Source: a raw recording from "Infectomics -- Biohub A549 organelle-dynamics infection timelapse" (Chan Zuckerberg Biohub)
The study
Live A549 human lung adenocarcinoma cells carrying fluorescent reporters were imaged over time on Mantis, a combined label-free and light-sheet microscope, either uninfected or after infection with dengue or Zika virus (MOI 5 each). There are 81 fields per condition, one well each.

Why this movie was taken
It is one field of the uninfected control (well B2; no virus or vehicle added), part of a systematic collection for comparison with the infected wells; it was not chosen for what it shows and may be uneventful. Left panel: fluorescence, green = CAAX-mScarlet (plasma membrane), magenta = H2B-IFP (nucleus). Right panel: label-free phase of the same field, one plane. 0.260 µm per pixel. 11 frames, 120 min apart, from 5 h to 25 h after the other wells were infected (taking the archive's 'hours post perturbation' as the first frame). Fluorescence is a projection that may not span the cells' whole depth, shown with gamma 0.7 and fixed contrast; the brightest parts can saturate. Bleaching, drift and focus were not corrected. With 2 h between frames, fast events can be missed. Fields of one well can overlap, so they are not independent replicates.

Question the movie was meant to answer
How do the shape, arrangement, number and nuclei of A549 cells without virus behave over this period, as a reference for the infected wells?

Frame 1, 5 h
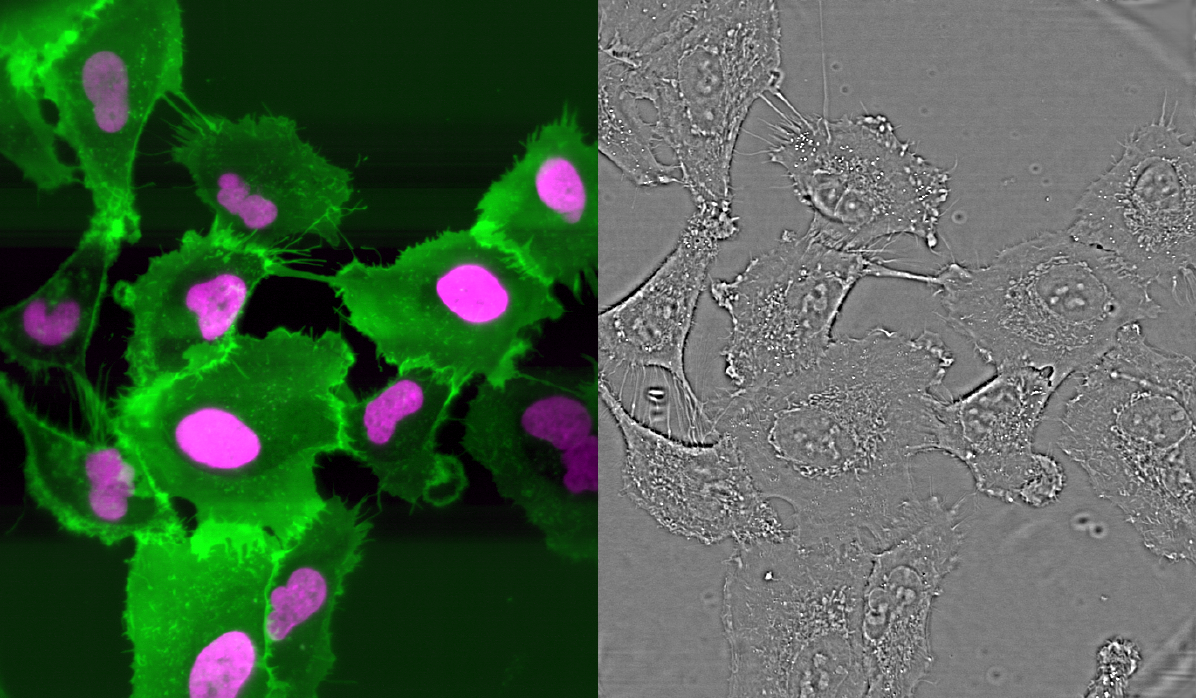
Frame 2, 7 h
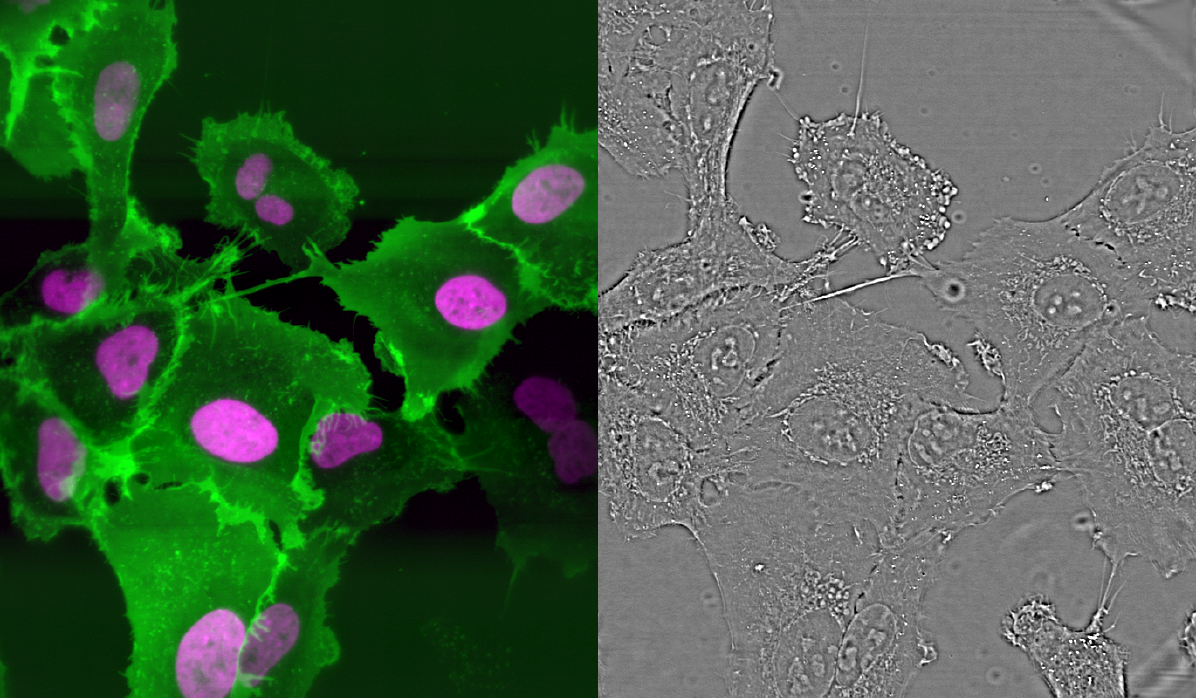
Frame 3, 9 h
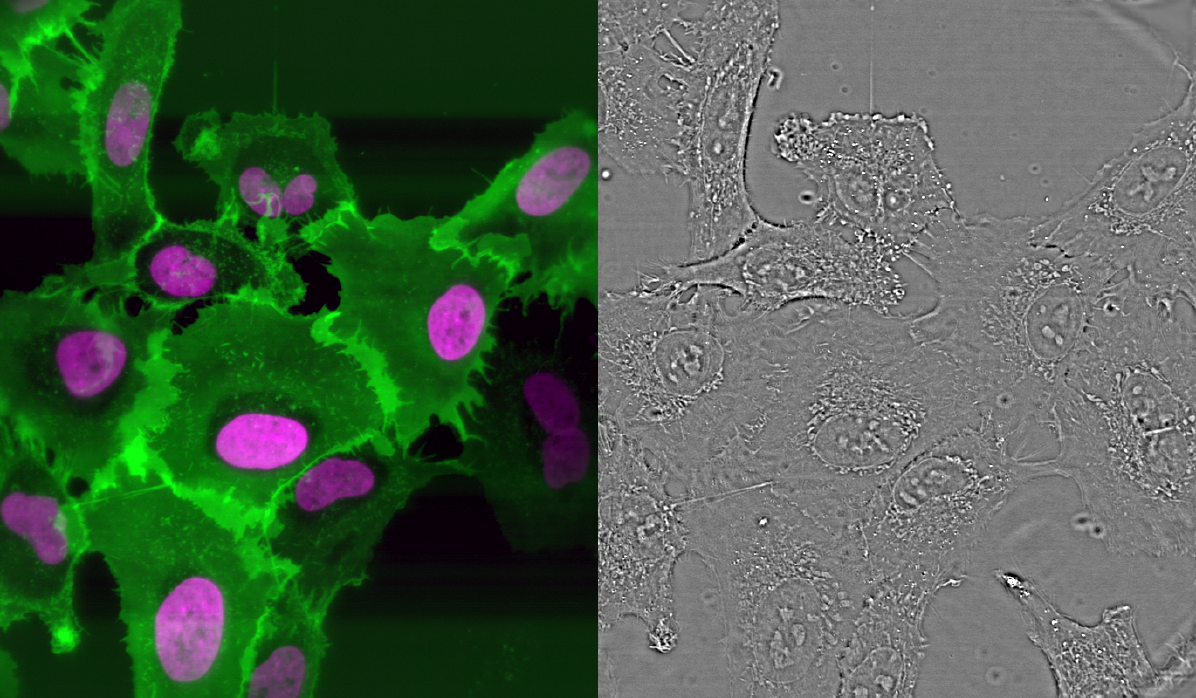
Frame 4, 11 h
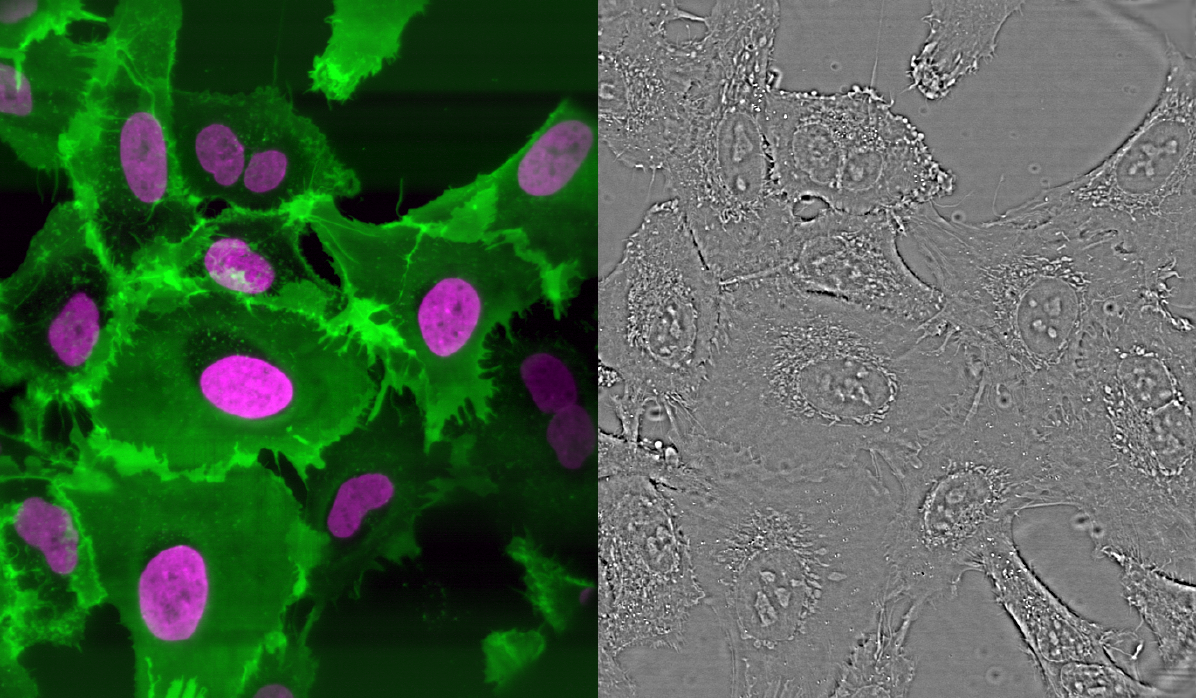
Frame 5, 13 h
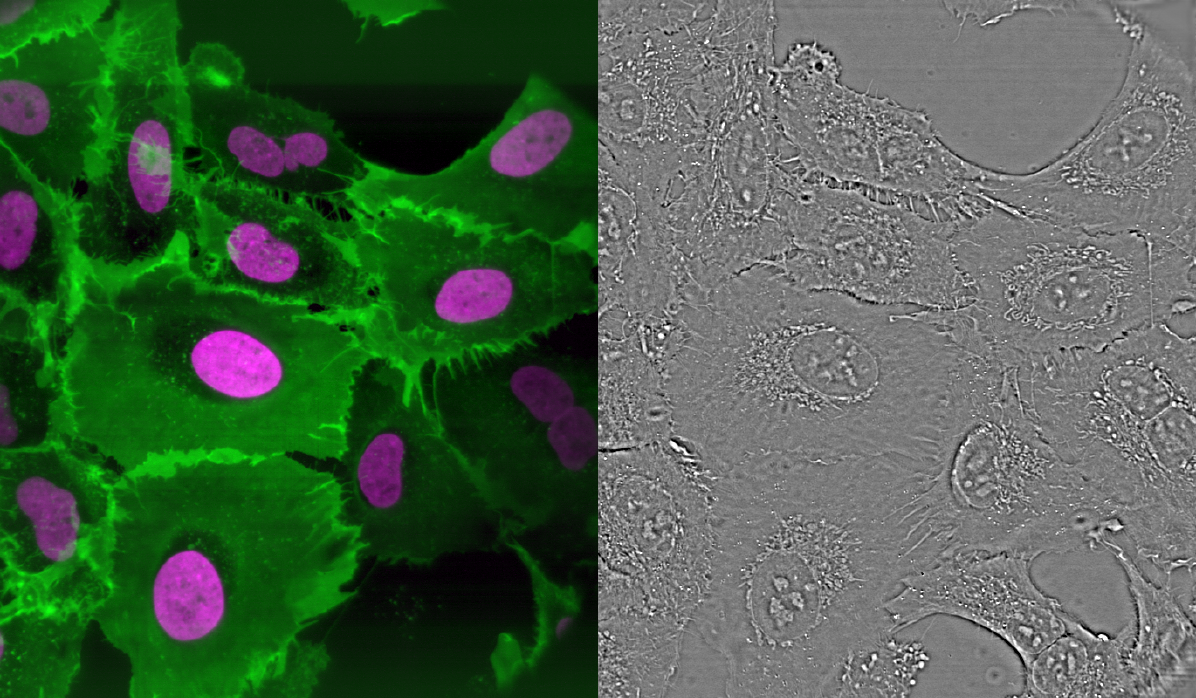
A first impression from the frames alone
A cell with two nuclei, probably linked by a chromatin thread, forms one H2B plate and yields two nuclei. Seen: one cell keeps two H2B bodies from 7 to 21 h, with a fine H2B thread across their cleft at 11 and 13 h. It rounds with a single compact H2B bar at 23 h and is replaced by two lobed interphase nuclei at 25 h. Known: binucleate cells can pool both chromosome sets on one spindle, giving mononucleate, near-tetraploid daughters, and A549 is generally described as p53 wild type, a background in which tetraploid cells often arrest. Inference: a bridge from an earlier faulty mitosis persisted through interphase and did not stop the next mitosis. This would be a spontaneous route to higher ploidy in an uninfected control. Daughter nuclear areas close to those of another division leave ploidy undecided.

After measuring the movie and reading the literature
A two-nucleus cell divides through one chromosome bar
In an untreated lung cancer culture, one cell carried two unequal nuclei for most of a day, with a thin chromatin thread between them in two frames, then rounded up with one visible bar of chromosomes and became two cells with one lobed nucleus each; such divisions are already known, and whether this cell had double the normal DNA could not be told.

One cell near the top of this uninfected field carries two nuclei for most of the movie and then divides. DNA content, spindle poles and nuclear envelopes cannot be tested in these data, so the claim that this raises ploidy stays untested.

What is seen, in one cell: a lobed nuclear group at 5 h, two unequal H2B bodies from 7 to 21 h, one compact bar in a rounded cell at 23 h, and two nuclei at 25 h on either side of a membrane line with a midbody-like body.

The thread is real signal at 13 h, where a ridge of 42 grey levels (background near 9) lies above a darker gap of 23, and probable at 11 h; the membrane channel shows no matching line. The open clefts of two other binucleate cells show none, while a thread-linked nuclear fragment in another field is plain at the same display. It may be a bridge or two opposed buds. It is not resolved from 15 h on, so its persistence to mitosis is not shown.

Nuclear size points both ways. Measured with one method, the two bodies together cover 115 µm² at 5 h, second smallest of 10 cells, and 277 then 210 before mitosis, inside the 181-279 of 7 dividing mononucleate cells. That fits one chromosome set split over two nuclei. Against it, the daughters, 217 and 203 µm², are the largest of 15 newborn nuclei, and their sum of 418 exceeds an apparent failed division (351). The two non-dividing binucleates are mostly larger than this cell (304-347 and 221-358), but the second overlaps it. Area depends on spreading and is not DNA. I hold a split single set (45%) and a doubled set (40%) as nearly equal.

The projection could affect the result: the bar holds only about 80 of 352-505 H2B units, so chromatin is missing and a second mass outside the depth is possible (10%). It cannot explain the two bodies or the two daughters. Frames 2 h apart also hide anaphase.

The sequence recurs in 0 of 5 other movies; 1 of 3 persistent two-body cells divided. That is too few for a rate or a comparison with infected wells.

There is no source paper. Binucleate cells forming one plate is cited as known in PMC3343085, and bipolar divisions of binucleates, some giving near-tetraploid daughters, were filmed and typed in PMC5355243. What remains is a single spontaneous example in untreated A549, and a reminder that two-nucleus cells also occur without virus.

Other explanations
1. Cytokinesis failure gave two full nuclei, then one spindle and near-tetraploid daughters (about 40%). For: largest daughters, summed and single. Against: small total at 5 h, ordinary total before mitosis, 60:40 inequality.
2. One set split into two unequal nuclei, reunited at mitosis (about 45%). For: total area follows a single nucleus; other3 shows a fragment split off by a thread after anaphase. Against: daughter sizes above; area is not DNA.
3. One deeply lobed nucleus in a single envelope (about 15%, overlapping 2). For: bodies near-touching throughout. Against: gap at 11 h, sharp phase line between them.
4. Two overlapping cells (below 3%). Against: one CAAX outline, both bodies gone at 23 h.
5. Thread as optical overlap, or two opposed nuclear buds (about 15%). Against: ridge above a darker gap at 13 h, no CAAX line, absent in two other binucleates.
6. Second chromosome mass outside the projected depth at 23 h (about 10%). Against: the daughters each have one nucleus.

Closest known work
Nearest: PMC5355243 (passages opened): live imaging of HBEC and MeT5A cells; binucleated cells divide in bipolar fashion and some give near-tetraploid mononucleated daughters, typed by FISH. Same: binucleate cell to two mononucleate daughters. Differs: asbestos or cytochalasin B, other lines, chromosomes counted. Untreated mononucleate cells became binucleate in 0.9% (HBEC) or 7.2% (MeT5A) of divisions.
PMC3343085 (passages opened): chromatin bridges cause cytokinesis failure and binucleates in HMECs with wild-type p53; cites as already known that binucleated cells form a single metaphase plate at the next mitosis. Differs: telomere dysfunction, no interphase thread followed in the passages read.
PMC2851613 (passages opened): HeLa H2B-GFP; micronuclei and buds from bridges, carried into the next mitosis. Differs: hydroxyurea, small micronuclei. It cites a 1994 video study of binucleate V79 mitosis (not opened).
PMC5438690 (passages opened): binucleates by failed cytokinesis in spheroids.
PMC6051344, PMC6505630 (abstracts only): micronuclear chromosomes in the next mitosis.
Left as new: only one spontaneous example in untreated A549, with a short-lived thread and undecided DNA content.

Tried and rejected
Corrected after rechecking: an earlier comparison used different thresholds for the other binucleates, gave only part of the other6 range, and gave too narrow a range for dividing mononucleate cells; a check repeats it with one method.
Integrated H2B as DNA: it varies about twofold between frames of one cell (352-679), with expression, and is cut short in mitosis. For the record, the daughters' sum (677) is 1.3-1.9 times the mother's last three values, against 1.2-1.3 in two other divisions.
Bar size as ploidy: joint smallest of 7 mitotic figures (26-110 µm²), but stage, orientation and truncation differ.
Rounded-cell size: about 28 x 21 µm read by eye, similar to two or three rounded cells; not measured, so not used.
Red and blue are the same signal. Local segmentation leaked for the o4 mother and one o5b daughter and, at the 0.4 threshold, for one o2b frame. Zika movies were not opened.

